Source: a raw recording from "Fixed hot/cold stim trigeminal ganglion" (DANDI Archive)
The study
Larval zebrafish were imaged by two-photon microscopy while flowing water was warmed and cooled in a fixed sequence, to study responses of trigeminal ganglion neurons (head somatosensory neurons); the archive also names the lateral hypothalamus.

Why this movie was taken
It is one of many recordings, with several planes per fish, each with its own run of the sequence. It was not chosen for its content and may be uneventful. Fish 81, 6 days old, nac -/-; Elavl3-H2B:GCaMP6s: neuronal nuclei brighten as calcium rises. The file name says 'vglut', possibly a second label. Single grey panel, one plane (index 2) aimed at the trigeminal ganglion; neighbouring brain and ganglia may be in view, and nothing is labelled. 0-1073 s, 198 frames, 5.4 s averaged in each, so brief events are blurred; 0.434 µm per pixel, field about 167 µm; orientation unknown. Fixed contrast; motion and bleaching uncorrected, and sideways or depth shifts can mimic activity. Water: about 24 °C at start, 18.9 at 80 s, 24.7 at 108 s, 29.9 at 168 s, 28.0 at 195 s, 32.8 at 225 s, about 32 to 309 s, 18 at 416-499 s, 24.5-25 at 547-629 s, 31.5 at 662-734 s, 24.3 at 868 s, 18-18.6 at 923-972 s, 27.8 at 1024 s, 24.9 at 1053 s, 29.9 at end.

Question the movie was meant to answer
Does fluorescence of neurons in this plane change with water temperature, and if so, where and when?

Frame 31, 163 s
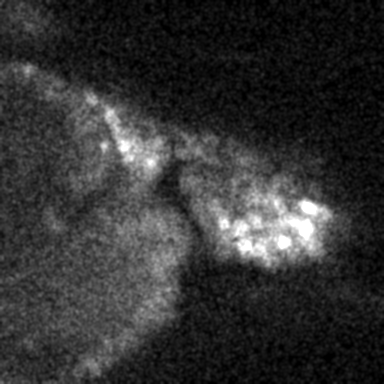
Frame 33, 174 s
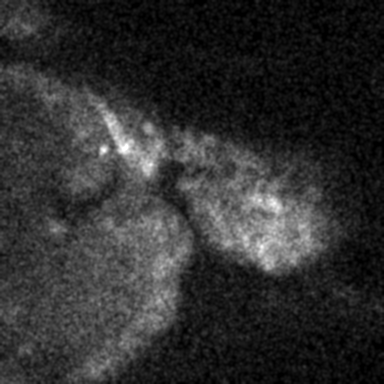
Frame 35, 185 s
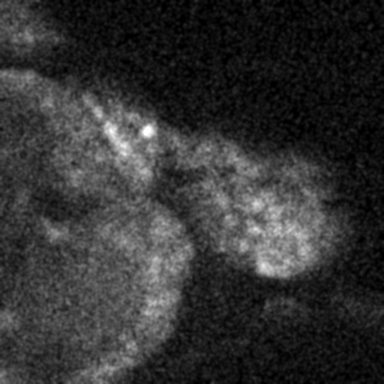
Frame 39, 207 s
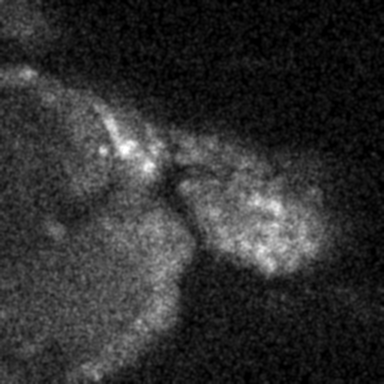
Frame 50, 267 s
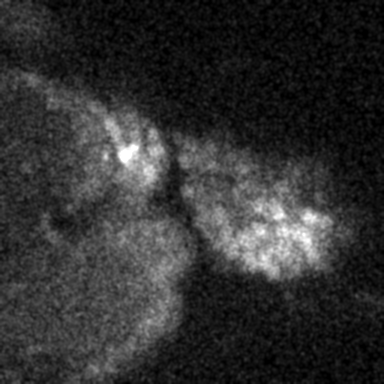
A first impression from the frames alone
Possible falling-temperature neuron at the brain edge that brightens in warm water. Seen: this nucleus brightens sharply at 180-185 s, as the water falls only from about 29.9 to 28 °C, and fades by about 202 s. A bright nucleus sits in nearly the same place at 0-27 s, when the water also begins to cool, and more weakly at 490-507 and 855 s. My notes put this down to the depth shift. However, at 550-577 s the depth excursion is at least as large and no such bright nucleus is visible, although the water is steady near 24.5 °C. Inference: the cell may respond to falling temperature, even from a warm baseline, rather than to cold itself. The match in depth between the two times was judged by eye, and the 490-507 s appearance does not fit pure cooling.

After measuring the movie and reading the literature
Brain-edge neuron flashes as warm water cools slightly
Once, in one of six recordings, a single nerve cell beside a larval zebrafish's face-sensing ganglion lit up while warm water cooled by about two degrees, and tissue drift alone does not explain it, but whether the cooling caused it is untested.

The first reader saw a brain-edge nucleus flash as warm water cooled slightly, and suspected a falling-temperature neuron. The tests that would decide this cannot be run here: there is no z-stack, no repeated small cooling in plane and no movement record. Models of cooling rate or temperature also failed to predict left-out periods.

The flash itself is real. The local signal rises from 0.20 at 174 s to 0.58-0.60 at 180-191 s, and falls to 0.24 at 202 s, with noise of about 0.026. This is one cell and one event. The tissue changes depth at the same moment, so the onset cannot be timed. Yet when similar planes return at 539-582 s the nucleus is dark. It is the largest difference in the field, 0.55 against 0.18 for the next structure. Depth shift alone is therefore unlikely, though a small local tilt is not excluded.

Could processing have made it? Averaging over 5.4 s blurs timing and mixes depths within a frame; a single optical plane lets cells enter and leave; saturation hides the true peak. None would make this nucleus alone differ between matched planes, and no successive frames are identical.

Cold is not required, since the cell is bright at 28-29 °C. The case for cooling is modest. In-plane frames in falling water exceed the others by 0.20 (circular-shift p=0.016), but the threshold was chosen afterwards and only six in-plane periods exist. Against it, the cell was bright from the first frame, when the water was barely changing. It halved between 49 and 70 s at similar depth while cooling continued. The spot was bright in steady 18 °C water, and dim at 1029 s during cooling, in one marginal frame. The longest cooling, 337-416 s, was out of plane. The 18 °C signal sits 1.1 µm from the other bright periods, so it may belong to a neighbour, or the tissue may have deformed.

No other movie gave a convincing repeat: 0 of 5, two of them unusable. Among 41 nuclei activated by all three strong coolings in the usable three, none responded to the small dip. This cell would not have passed that selection, so the comparison is loose; it makes the cell unusual if thermally driven, but also favours coincidence.

No paper is attached, and ten searches found none. The nearest work opened describes fly neurons that track temperature change independent of level. What would be new is such a signal for a slow fall from warm water in one zebrafish neuron. I keep only the narrower claim: a genuine activity change in one neuron, seen once from a warm baseline, cause untested.

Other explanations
1. Spontaneous, motor, flow or movement-related activity that coincided (about 36%). For: bright at time 0; one warm-dip event; 0 of 5 repeats; an abrupt tissue shift occurs at the same moment; models fail. Against: falling-water frames brighter on average (circular-shift p=0.016). Not testable: no behaviour record.
2. Depth shift alone (about 8%). For: onset coincides with PC1 jump -0.13 to 0.31. Against: dark in eight matched frames, field-wide outlier 0.55 against 0.18. Small local tilt not seen by texture remains possible.
3. Delayed response to the preceding warming, peak 168-169 s (about 7%). For: the ganglion brightens at 163 s. Against: bright at 0-49 s with no recorded warming before. Later warm onsets fall out of plane, so poorly tested.
4. Absolute cold tuning alone (about 4%). For: bright at 18 °C. Against: brightest at 28-29 °C; fades as water gets colder at 49-70 s.
5. Two neighbouring nuclei (about 35%, overlaps the others). For: centroid 2.5 px lower at 462-511 s than in the other bright periods, including 860-882 s at similar PC1. Against: both lie largely in one outline, and deformation could shift a single nucleus.

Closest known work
Nearest opened: PMC10624821 (passages). Drosophila second-order thermosensory neurons fire at the onset of heating or cooling independent of absolute temperature. Same: signalling change rather than level. Differs: fly, both directions, steps near 1 °C/s, electrophysiology. Left as new, if the cause were proved: one zebrafish brain-edge neuron, a fall of about 0.07 °C/s from 30 °C.
PMC7657583 (passages): TRPM8 review; shared topic only.
PMC9701816, PMC10641456 (openings only): fly-larva temperature sensing, including fast and slow change.
PMC10770330 (opening only): C. elegans ASH neurons mediate avoidance of rapid cooling.
Memory lead, not tested: larval zebrafish hindbrain and trigeminal heat-processing studies; not found by search.

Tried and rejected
Global registration alone (drift about 14 px) was replaced by local registration. Similarity to the event's own frames was rejected as a depth measure because adjacent frames inflate it. Models of depth plus temperature, rate or time failed across periods. The simple dip search was rejected for fish 45 plane 1 and fish 80, where many sites step together, as with plane shift. The cooling-rate map finds cooling-locked sites in other fish (r up to 0.73; circular-shift maxima 0.24-0.60), a positive control; this nucleus was not among its six top sites in the main movie. Identical successive frames: none.

